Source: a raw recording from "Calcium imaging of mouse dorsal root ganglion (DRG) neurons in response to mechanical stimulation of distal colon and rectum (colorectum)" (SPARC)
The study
The authors remove mouse colorectum with its spinal nerves and T12 to S1 dorsal root ganglia (DRG), keep them alive in warm Krebs solution, and image ganglia while stimulating the colorectum mechanically, then chemically, to characterise its sensory neurons and map where they lie.

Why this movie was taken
It is one of many recordings in that survey, not chosen for what it shows. S1 ganglion, female, 16.7 weeks, saline group. VGLUT2 sensory neurons express the calcium sensor GCaMP6f (brighter when calcium rises); widefield. The stimulus, read from the file name, is probably graded distension (15 to 60 mmHg steps); onset times are not recorded. Only a small share of a ganglion's neurons serve the colon. Top: fluorescence as deposited, reduced in size. Bottom: same field, aligned, each spot's rise over baseline relative to its surroundings (black none, white 4%), lightly smoothed; it hides field-wide changes, and movement, focus shifts or debris can light it up. Rings or crescents when tissue shifts are probably dust. 165 frames, one in 10 of 1643 kept, so brief events can be missed. No time stamps (complete recordings last about 30 to 35 s) or scale.

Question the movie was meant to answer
Do any neurons in this ganglion change their calcium signal during colorectal stimulation, and if so which, when and for how long?

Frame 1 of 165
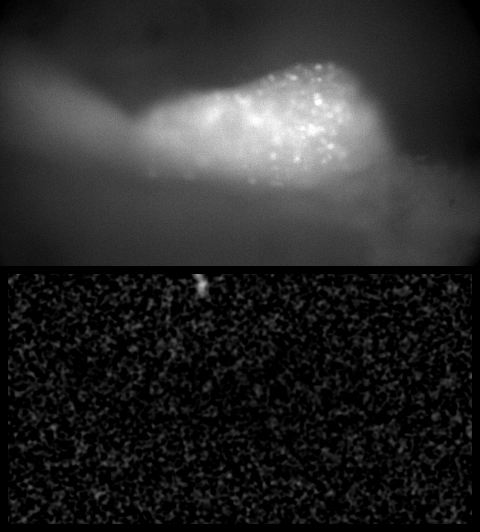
The S1 dorsal root ganglion holds the cell bodies of sensory neurons whose axons run out to the pelvic organs and skin and inward to the spinal cord. Only a small share serve the colorectum, mostly, from other work, through the pelvic nerve. Stretching the gut wall should open mechanosensitive channels in their endings. The resulting spikes travel up the axon and, on invading the soma, open voltage-gated calcium channels, so GCaMP6f brightens over tens to hundreds of milliseconds and fades more slowly. The probable distension steps test which neurons fire, at what load, and whether they keep firing.

The neurons now appear to be at rest. Sharp, bright somata crowd one end of the ganglion, while the rest is a haze from cells lying out of focus and from axons, with a nerve or root tapering away at the other end. That brightness reflects reporter level, resting calcium and depth, so a bright soma is not necessarily an active one. Over the ganglion, the rise-over-baseline map shows only noise. Its one strong spot lies outside the ganglion, over the bath, where there are no somata, so it is probably drifting debris. Brief or field-wide calcium changes could still escape this view.

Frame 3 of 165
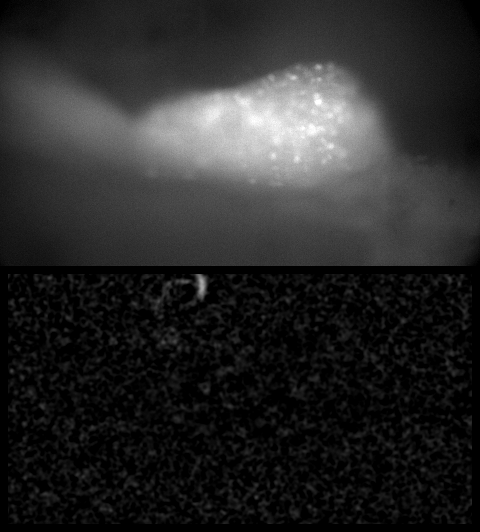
The ganglion's neurons remain at rest as far as this view can tell. The sharp somata keep their relative brightness, and none produces a cell-sized rise that stands clear of the noise. One faint speck over the hazy middle of the ganglion is too weak to call a response. If the recording has a typical length, this interval covers roughly 0.4 s, long enough for GCaMP6f to report a burst of spikes reaching a soma. The colonic afferents here are therefore probably not yet being driven strongly, either because distension has not begun or because the load is below their threshold.

The ganglion also holds still, so nothing yet shows the gut pulling on its nerves, which slightly favours distension not having begun. The signal beyond the ganglion's edge has become an arc with a fainter partner, so my earlier reading of drifting debris now looks less likely than dust or stray light in the optics. No somata lie there to produce it.

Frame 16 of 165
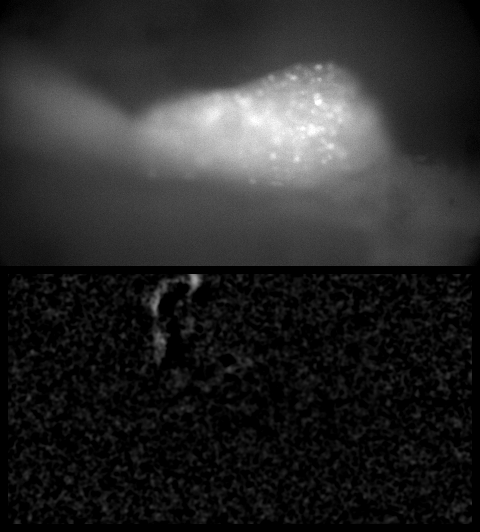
The S1 neurons still show no identifiable calcium response over about another 2.5 s, if the recording has a typical length. No soma in the sharp cluster rises and stays above the noise, so any colonic afferents among them are probably not firing enough to load the soma with calcium. In other work many pelvic afferents respond at low distending pressures, and in the L6 ganglion about a third of colorectal afferents answered even the 15 mmHg step (PMC6513768), so a stimulus that has not yet begun would be a simple explanation. The ganglion's stillness fits that: a gut being filled would be expected to tug on the attached nerves. Few colonic cells in focus, or firing too sparse for GCaMP6f to report, would look the same.

A weak dark-and-bright pair at the ganglion's upper edge does not behave like a neuron firing, since it has no compact, climbing centre. It cannot be blamed on tissue movement either, because the ganglion has not measurably shifted. Outside the ganglion the arc has lengthened into a hooked band with a dark partner. It changes while the tissue is still, so it says nothing about gut movement, and there are no somata there to produce it.

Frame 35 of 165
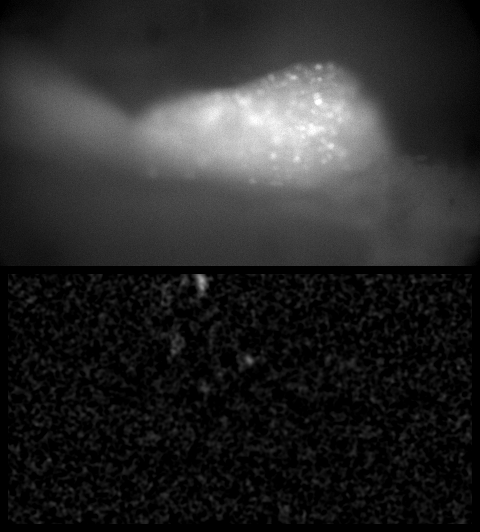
Most S1 neurons stay quiet over about another 3.5 to 4 s, if the recording has a typical length, but the preparation is now being pulled and one candidate response appears. From about frame 34 the whole ganglion starts to move, by a small fraction of a soma's width, after holding still since the recording began. The gut beginning to fill and tugging on its nerves would do this, so distension has probably started, although no onset is recorded.

At almost the same moment a compact, roughly soma-sized rise stands out at the ganglion's upper edge, beside the crowded somata. It was absent at frame 32 and shows from frame 33, a plausible rate for GCaMP6f reporting a burst of spikes. A colonic afferent crossing its threshold would look like this. Movement could still contribute, because the spot sits on a steep brightness edge with a dark area beside it. A movement artefact should last as long as the displacement, whereas a neuron that fired should stay put and then fade with GCaMP6f's decay. Two fainter specks in the hazy middle remain too close to noise to count.

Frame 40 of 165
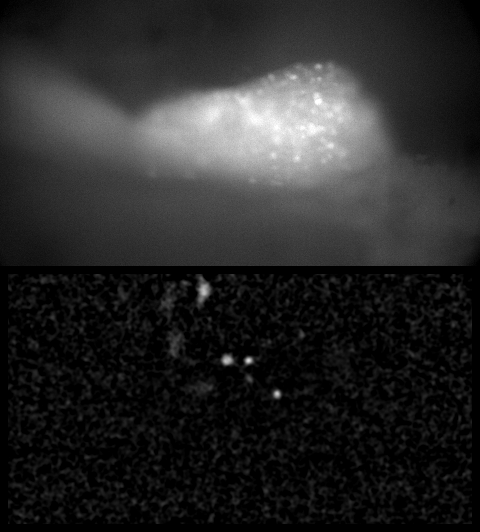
Sensory neurons in S1 now appear to be firing in response to the pull on the preparation. Three compact, soma-sized calcium rises stand out: two close together near the ganglion's upper edge, an inner one toward the sharp cluster and an outer one toward the nerve, and one deeper in, beside the cluster. The inner edge cell is the candidate seen earlier; it stayed put and strengthened. The outer edge cell and the deeper cell start at about frame 37 and climb steeply through frame 40, within roughly 0.8 s at typical recording length. A spot in the sharp cluster begins a fainter rise from about frame 38.

The ganglion finishes moving by about frame 38 and then holds its new position, yet the cells keep brightening, so movement alone does not explain them. A continuing climb suggests spikes arriving faster than GCaMP6f calcium decays; in a preparation of this kind single spikes raised the signal by about 3% or more, faded within 1 to 2 s and summed above 0.5 Hz (PMC6513768). Onset within a few frames of the displacement suggests distension recruiting afferents with similar thresholds, though the cells' targets are unknown. The outer edge cell is broader, so it probably lies out of focus. Fainter patches remain uncertain.

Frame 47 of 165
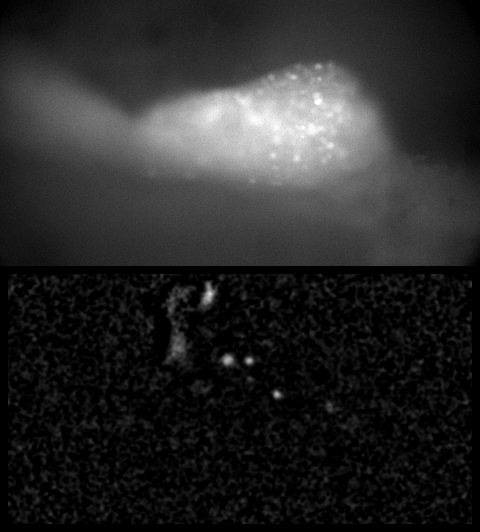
The three responding neurons keep their calcium raised for roughly another 1.4 s, if the recording has a typical length, but their climb ends. The deeper cell peaks at about frame 41 and dims slightly. The inner edge cell goes on rising to about frame 44 and then declines, while the outer one dips to about two thirds of its peak by frame 44 and recovers by 47. Calcium entry with each spike is probably now roughly balanced, or slightly outpaced, by pumping and buffering. Continued firing under a maintained load, with some adaptation, would produce this, and the outer cell's swing looks like separate clusters of spikes, each decaying in about a second.

The ganglion holds its displaced position throughout, so these changes are not movement, and a load that is still applied is the simpler reading. The bath band strengthens again between frames 43 and 45, yet the three cells do not follow it. The faint spot in the sharp cluster keeps building, roughly doubling by frame 45, so that neuron responds from near the start but loads calcium slowly. Most other somata remain quiet.

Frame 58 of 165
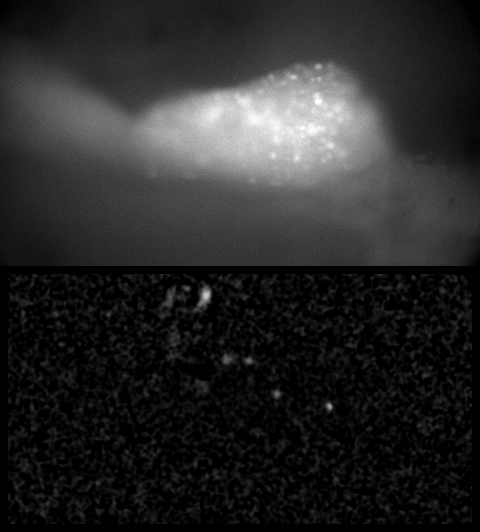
The first group's response wanes while the cluster cell's builds, so the sensory cells differ in time course under the same maintained load. The spot in the sharp cluster, faint since early in the bout, strengthens most between frames 49 and 53 and then stays compact and fixed through frame 58, roughly another second if the recording has a typical length. Firing that builds up slowly would explain this, as would spikes that sum slowly; a higher threshold reached as load rises fits less well, because the cell began rising soon after the others.

The deeper cell dims gradually, and the inner edge cell partly recovers near frame 55 before falling by 58, consistent with adaptation, fewer spikes and calcium being cleared. The outer edge cell nearly vanishes by frames 53 to 55, then partly returns by 57 to 58. The ganglion is not moving during this swing, so a pause and renewed sparse firing now fits better than movement, although the changing bath band nearby leaves some doubt. A weak spot also flickers toward the ganglion's lower side around frame 56, too brief to interpret alone.

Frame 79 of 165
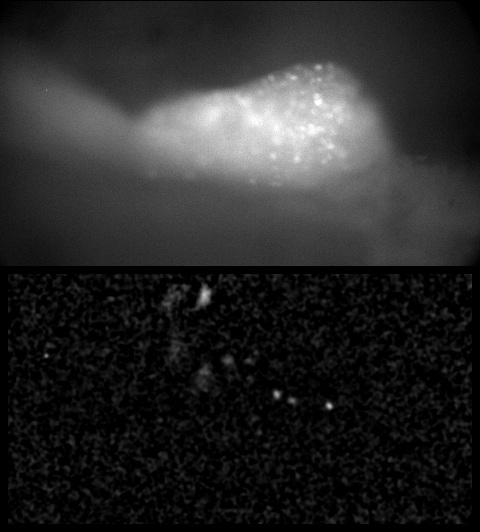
The S1 neurons finish one bout of calcium signalling and begin a second, each in step with a movement of the preparation. At about frames 62 to 65 the ganglion slips back toward its starting position, as it would if the gut were released. The two edge cells have largely faded by then, apart from weak flickers, and the deeper and cluster cells decline into the noise by about frames 69 to 72. Spiking probably stopped or became sparse while pumps cleared the calcium.

The ganglion jerks again at frames 73 to 74, and by 75 the inner edge, deeper and cluster cells light up in the same places. The outer edge cell follows by 77 and a new compact spot beside the deeper cell by 78. A weak lower-side spot shows at 76 to 77. A second, probably higher, distension step would explain this. By frame 79 the deeper and cluster cells are strong, and the inner edge cell is already dimming. The cluster cell starts with the rest and again keeps building.

A blurred rise toward the nerve end also appears with this onset, just beside the older hazy-middle patch. Its timing favours an out-of-focus neuron, absent from the first bout, over movement alone.

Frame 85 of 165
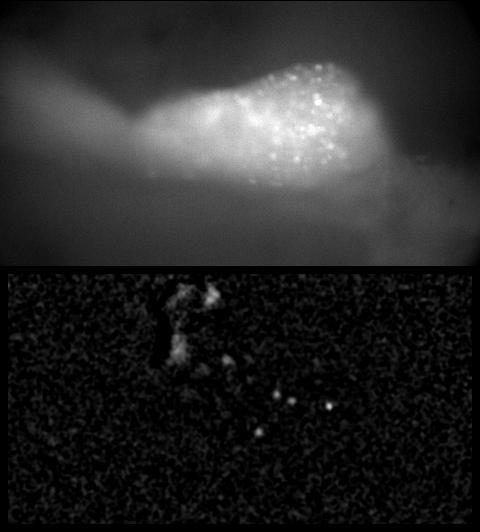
A lower-side S1 neuron builds its calcium to a clear response during the second bout. Weakly visible just after the bout began, it dims briefly, then climbs in place from about frame 80 through 85, roughly 1 s at typical recording length. This gradual climb fits spikes arriving faster than the soma clears calcium. It only flickered in the first bout, so a larger load may now be driving it harder, although slowly building firing would look similar.

The cell beside the deeper one goes on strengthening and the cluster cell peaks near frame 83, probably through continued firing, while the deeper cell holds and then dims modestly, as adaptation would produce. The inner edge cell only flickers. The outer edge cell swings up and down and ends slightly stronger. The ganglion holds still in its new position, so these changes are probably calcium rather than displacement, even though a diffuse band beside a dark strip grows just outside it.

The blurred nerve-end rise holds through about frame 83 and then falls by nearly half. Because it began with the bout and fades while the tissue is still, a neuron lying out of focus explains it better than movement.

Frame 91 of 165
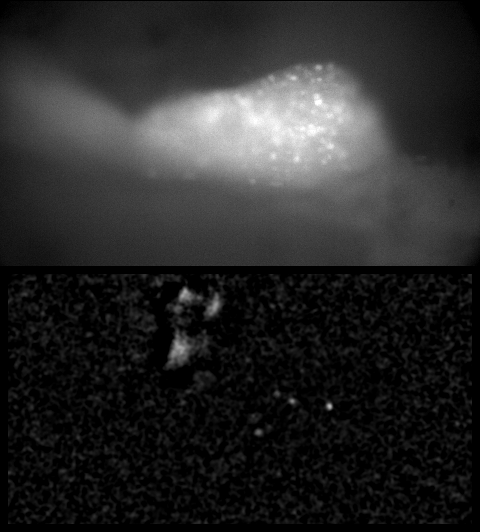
The second bout begins to wane unevenly: some S1 neurons keep their calcium raised while others clear it, over roughly 1.2 s at typical recording length. The cluster cell climbs to its strongest signal near frame 88 and is still bright at 91, and the cell beside the deeper one peaks near 88 to 89, so both are probably still firing fast enough to offset calcium removal. The deeper cell fades to about half, and the lower-side cell dims between frames 86 and 89 and then lingers, as slowing spiking would produce. The ganglion keeps its displaced position, so the load is probably still on and the fading cells are adapting. Slowly and quickly adapting endings could explain the difference, though differences in calcium clearance would look similar.

The outer edge cell brightens to a peak at about frame 87 and is lost by 91, less than 1 s later. With the tissue still, a short burst of spikes followed by calcium clearance is the likelier reading, although the neighbouring bands outside the ganglion are also changing. The nerve-end rise has nearly gone; a faint patch by frame 91 beside the dark strip is too diffuse to call a cell.

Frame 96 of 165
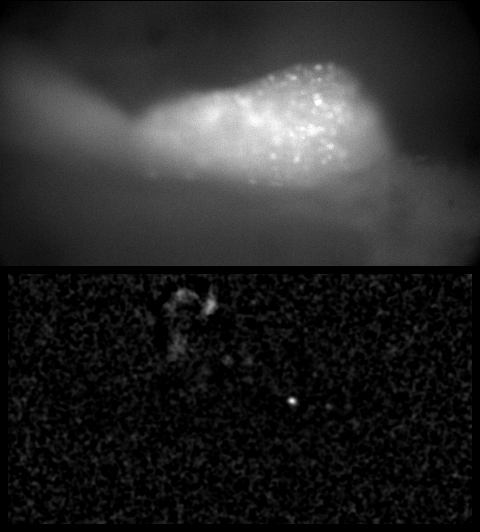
Most responding S1 neurons fall silent or fire only sparsely over roughly 1 s at typical recording length, while one starts a fresh burst. The cell beside the deeper one keeps a moderate signal through frame 93, then doubles in place by frame 96, becoming the strongest response in the ganglion. Renewed spiking is therefore bringing calcium in faster than the soma removes it. The cluster cell instead declines to a trace, and the deeper and lower-side cells sink into noise, as pumps would clear calcium once spikes slow. The cluster cell built slowly and peaked late, but it does not last out the step.

Because these neighbours diverge, a focus shift is an unlikely cause. The ganglion also stays in its displaced position, so neither a new load step nor release of the gut is apparent at the burst. Irregular or ongoing firing in this one neuron would explain it, as would slow creep of the gut wall under its receptive field. Weak spots flicker at the upper edge, the outer one from about frame 94 and the inner by 96. They are too slight to mark a new bout.

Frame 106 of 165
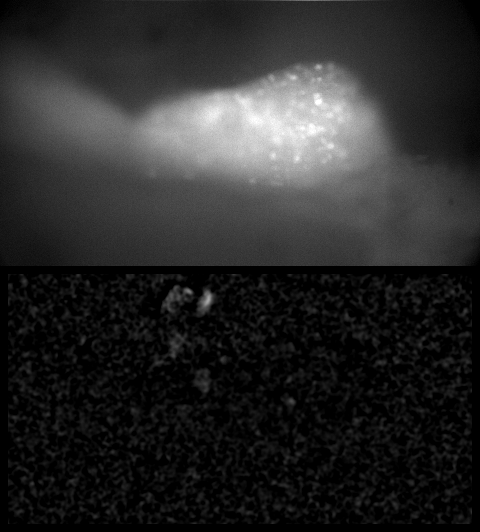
The S1 neurons come to the end of the second bout as the preparation slips back. The cell beside the deeper one peaks at about frame 97, and between roughly 100 and 103 the ganglion moves back toward its earlier position, as it would if the gut were released. The cell then dims clearly and leaves only a trace by 106, so its spiking has probably slowed or stopped and pumps and buffers are clearing the calcium.

Around this release, two adjacent compact rises emerge toward the ganglion's lower side, both faintly at frame 99 and distinctly by 101 to 103; they fade together by 106, after roughly 1 to 1.4 s at typical recording length. One is at the lower-side cell's place. A few spikes as the wall unloads could explain them, but they begin about a frame before the clear movement, so irregular late firing is equally possible.

The upper-edge cells only flicker, the outer one weakly from about 101 to 105. The hazy-middle patch returns from about frame 99. It appears as the tissue moves, so movement remains plausible, although a deep, out-of-focus neuron could blur this way.

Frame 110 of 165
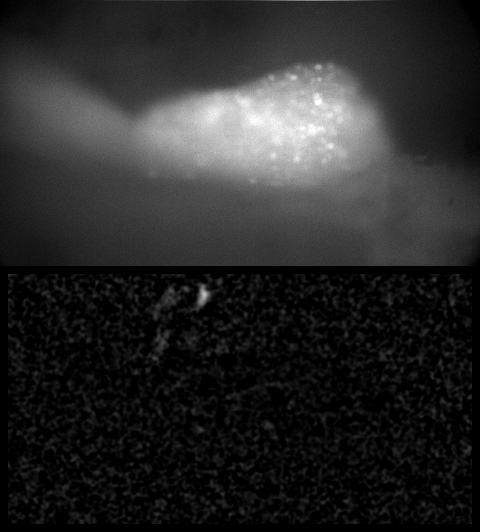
The S1 neurons fall nearly silent again over about 0.8 s at typical recording length. The cell beside the deeper one loses its last clear trace by about frame 108, and neither the upper-edge nor the sharp-cluster cells stand out from the noise. Spiking has probably stopped or become too sparse for GCaMP6f to report while pumps and buffers bring calcium back toward rest. The ganglion eases toward its rest position without a new jerk, as it did after the first bout, so a pause between distension steps is the likeliest explanation, with adaptation to a load still present a poorer fit. By frame 110 a faint compact spot appears near the lower-side cell, but one weak frame is not a response.

The hazy-middle patch fades by frame 107 and is gone by 108, while the bands over the bath shift and stretch toward the nerve end. The tissue drifts only slightly over these frames, so movement does not clearly account for the loss, and a deep neuron clearing calcium is not excluded. Because the bands persist while the neurons go quiet, whatever lights the bath does not reproduce the earlier cell-sized rises.

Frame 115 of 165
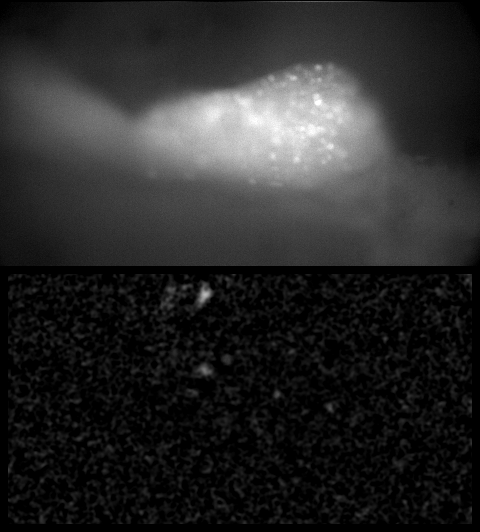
The S1 neurons begin a third bout after a pause in which nothing cell-sized persisted. At about frames 112 to 114 the ganglion is displaced again, and within about 0.4 s at typical recording length calcium rises in several somata. The nerve-end site, blurred in the second bout, returns first and strongest by frame 114 with a faint spot at the cluster cell; by 115 the outer edge cell and the deeper cell join them. The inner edge cell of the first bout stays silent. Their somata are probably loading calcium from renewed spikes, and the joint onset just after the pull suggests a shared drive rather than independent spontaneous firing.

Bouts now start near frames 35 to 38, 75 and 114, roughly every 7 to 8 s at typical length, and each follows a displacement by a few frames at most. Evenly timed distension steps explain that rhythm best: a published version of this preparation used four 5 s pressure steps and had nifedipine, which relaxes gut muscle, in its bath (PMC6513768). Regular gut contractions are therefore less likely.

The outer edge, deeper and cluster cells are still weak. The faint spot near the lower-side cell vanished by frame 111, so it was not a response.

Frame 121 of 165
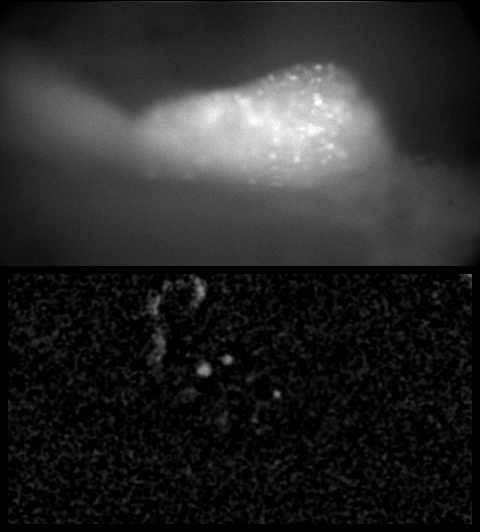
The third bout is now established: the nerve-end cell and the outer edge cell keep loading calcium over about 1.2 s at typical recording length, and the deeper cell keeps its calcium raised. The nerve-end signal rounds into a compact, soma-sized spot, and the outer edge cell climbs from faint to distinct by about frame 119, so spikes are probably arriving faster than pumps and buffers clear calcium.

Two of these cells, the outer edge and the deeper one, also opened the first bout, as expected of low-threshold afferents recruited by each distension step. The third is different: the inner edge cell that opened the first bout is silent, and the nerve-end cell, absent then, has taken a leading part. A threshold above the first step could explain the newcomer, and loss of responsiveness after repeated stretch could explain the dropout.

The cluster cell gives only a brief rise, peaking at frame 115 and gone by about 119. That is short enough for one or a few spikes at the onset. Apart from a brief twitch near frame 120 the ganglion holds its new position, so the climbing signals are unlikely to be movement, although the bath band lengthens from frame 119. Faint patches in the hazy middle and toward the lower side remain uncertain.

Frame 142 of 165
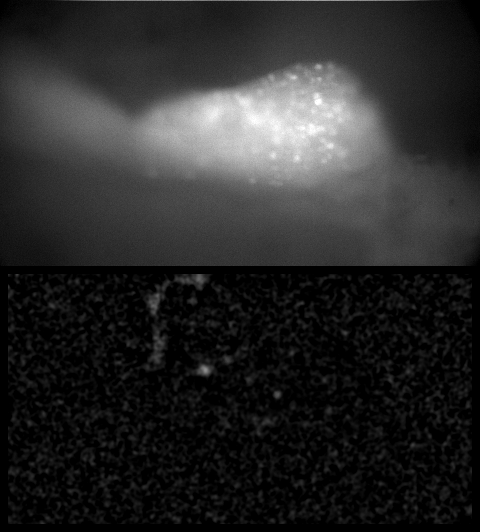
The third bout runs on for roughly another 4 s at typical recording length, with a few S1 neurons briefly joining before it wanes. The nerve-end cell keeps its calcium high almost throughout and dims only modestly by frame 142. The ganglion stays displaced until it jerks back at about frame 141, so this cell fires through nearly the whole step and its ending probably adapts slowly, although slow calcium clearance could also prolong the signal. The outer edge cell holds until about frame 130, then comes and goes, strong again at 135 to 137. Separate short bursts would look like this. The deeper cell weakens by 137 and then partly recovers.

By frame 128 the cell beside the deeper one and a lower-side spot appear faintly, and both are lost by 135. Each had a stronger response in the second bout, so recruitment does not simply grow from bout to bout. The cluster cell, after its brief rise at the onset, returns at about 124 to 127, dips, peaks near 135 and is gone by 142, which suggests intermittent firing rather than one late recruitment. The bath band and its dark flank still fluctuate, so these weak late rises remain tentative.

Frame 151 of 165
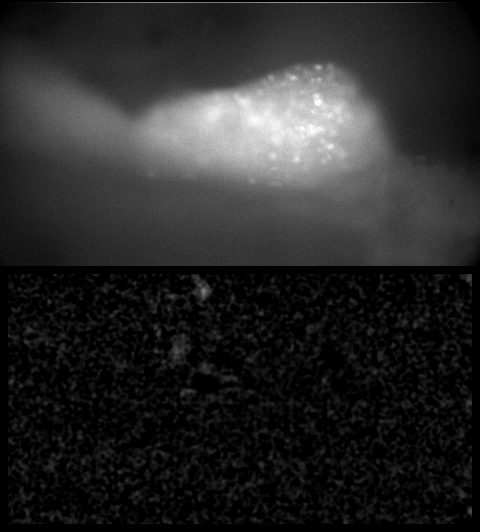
The third bout ends just after the preparation slips back, as the S1 neurons fall silent or fire too sparsely to detect. The ganglion returns toward rest from about frame 141 to 149, as if the gut had been released. The deeper cell and the outer edge cell still show calcium at 143 and are lost by about 147 to 148, and the nerve-end cell fades steadily to a trace by 148, all in little over 1 s at typical recording length. Pumps and buffers clearing calcium after spiking stops would explain this, with release of a distension step probably ending the drive for all three. The nerve-end cell had fired through most of the step and faded only with the release, as a slowly adapting ending would.

A dark patch forms just below the nerve-end cell by frame 147 and gains patchy rims by 151. It lies beside the cell rather than on it, and the cell itself never falls below its surroundings. It may be a deeper structure dimming or a change of focus, so it says little about the cell's firing.

No neuron has clearly restarted by frame 151, but the ganglion is just beginning to move again and the nerve-end site shows a faint rise, about when the earlier spacing would predict a fourth bout.

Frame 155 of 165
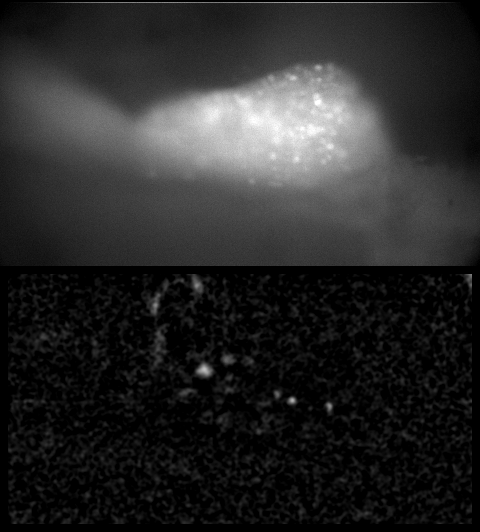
The S1 neurons begin a fourth bout, again just as the ganglion is displaced, at about frame 151. The nerve-end cell and, faintly, the inner edge cell rise by frame 152. The deeper cell, the cell beside it, the cluster cell and the outer edge cell follow at about 152 to 154 and then strengthen in place through 155, all within about 0.6 to 0.8 s at typical recording length. Spikes are probably reaching these somata faster than calcium is cleared. The inner edge cell, silent through most of the third bout, gives only a weak rise that is already falling by 155, and the lower-side cell barely flickers.

The displacement comes 39 frames after the last, as the earlier ones did. Four evenly spaced bouts, each following a pull on the preparation, fit four pressure steps, with the highest load now driving the cell beside the deeper one, late or weak before, almost from the start. However, the third bout drew in fewer cells strongly than the second, so recruitment does not simply grow.

The nerve-end signal is the brightest. It rises at its own place with the rest of the cells, beside rather than from the dark patch, so it is probably a neuron, though still out of focus.

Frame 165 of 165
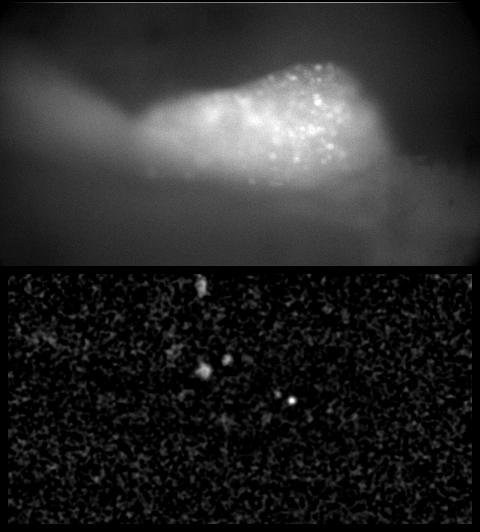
The fourth bout is still running when the recording ends, so these S1 neurons hold raised calcium for at least about 2.5 s at typical recording length, with the ganglion still displaced. The brighter of the two deeper cells, the one nearer the sharp cluster, climbs quickly to about frame 160 and stays at that level to the end. The outer edge cell peaks near 158, then dims slightly. Spikes are probably still offsetting calcium removal in both. The other deeper cell climbs modestly to about 162 and slips back. The cluster cell holds until about 161, then fades and is lost in the noisier last frame, perhaps through adaptation. The inner edge cell's weak rise is gone by 160.

The nerve-end cell holds steady while the bath band fades, revives and breaks up, which supports calcium, although a dark flank lingers beneath it.

Overall, a handful of neurons respond in four bouts about 7 to 8 s apart, in changing combinations, and each bout follows a displacement of the ganglion. That pattern fits four distension steps much better than gut contractions. Which pressure each step reached is not recorded, and tracing has not confirmed the cells' colonic targets.

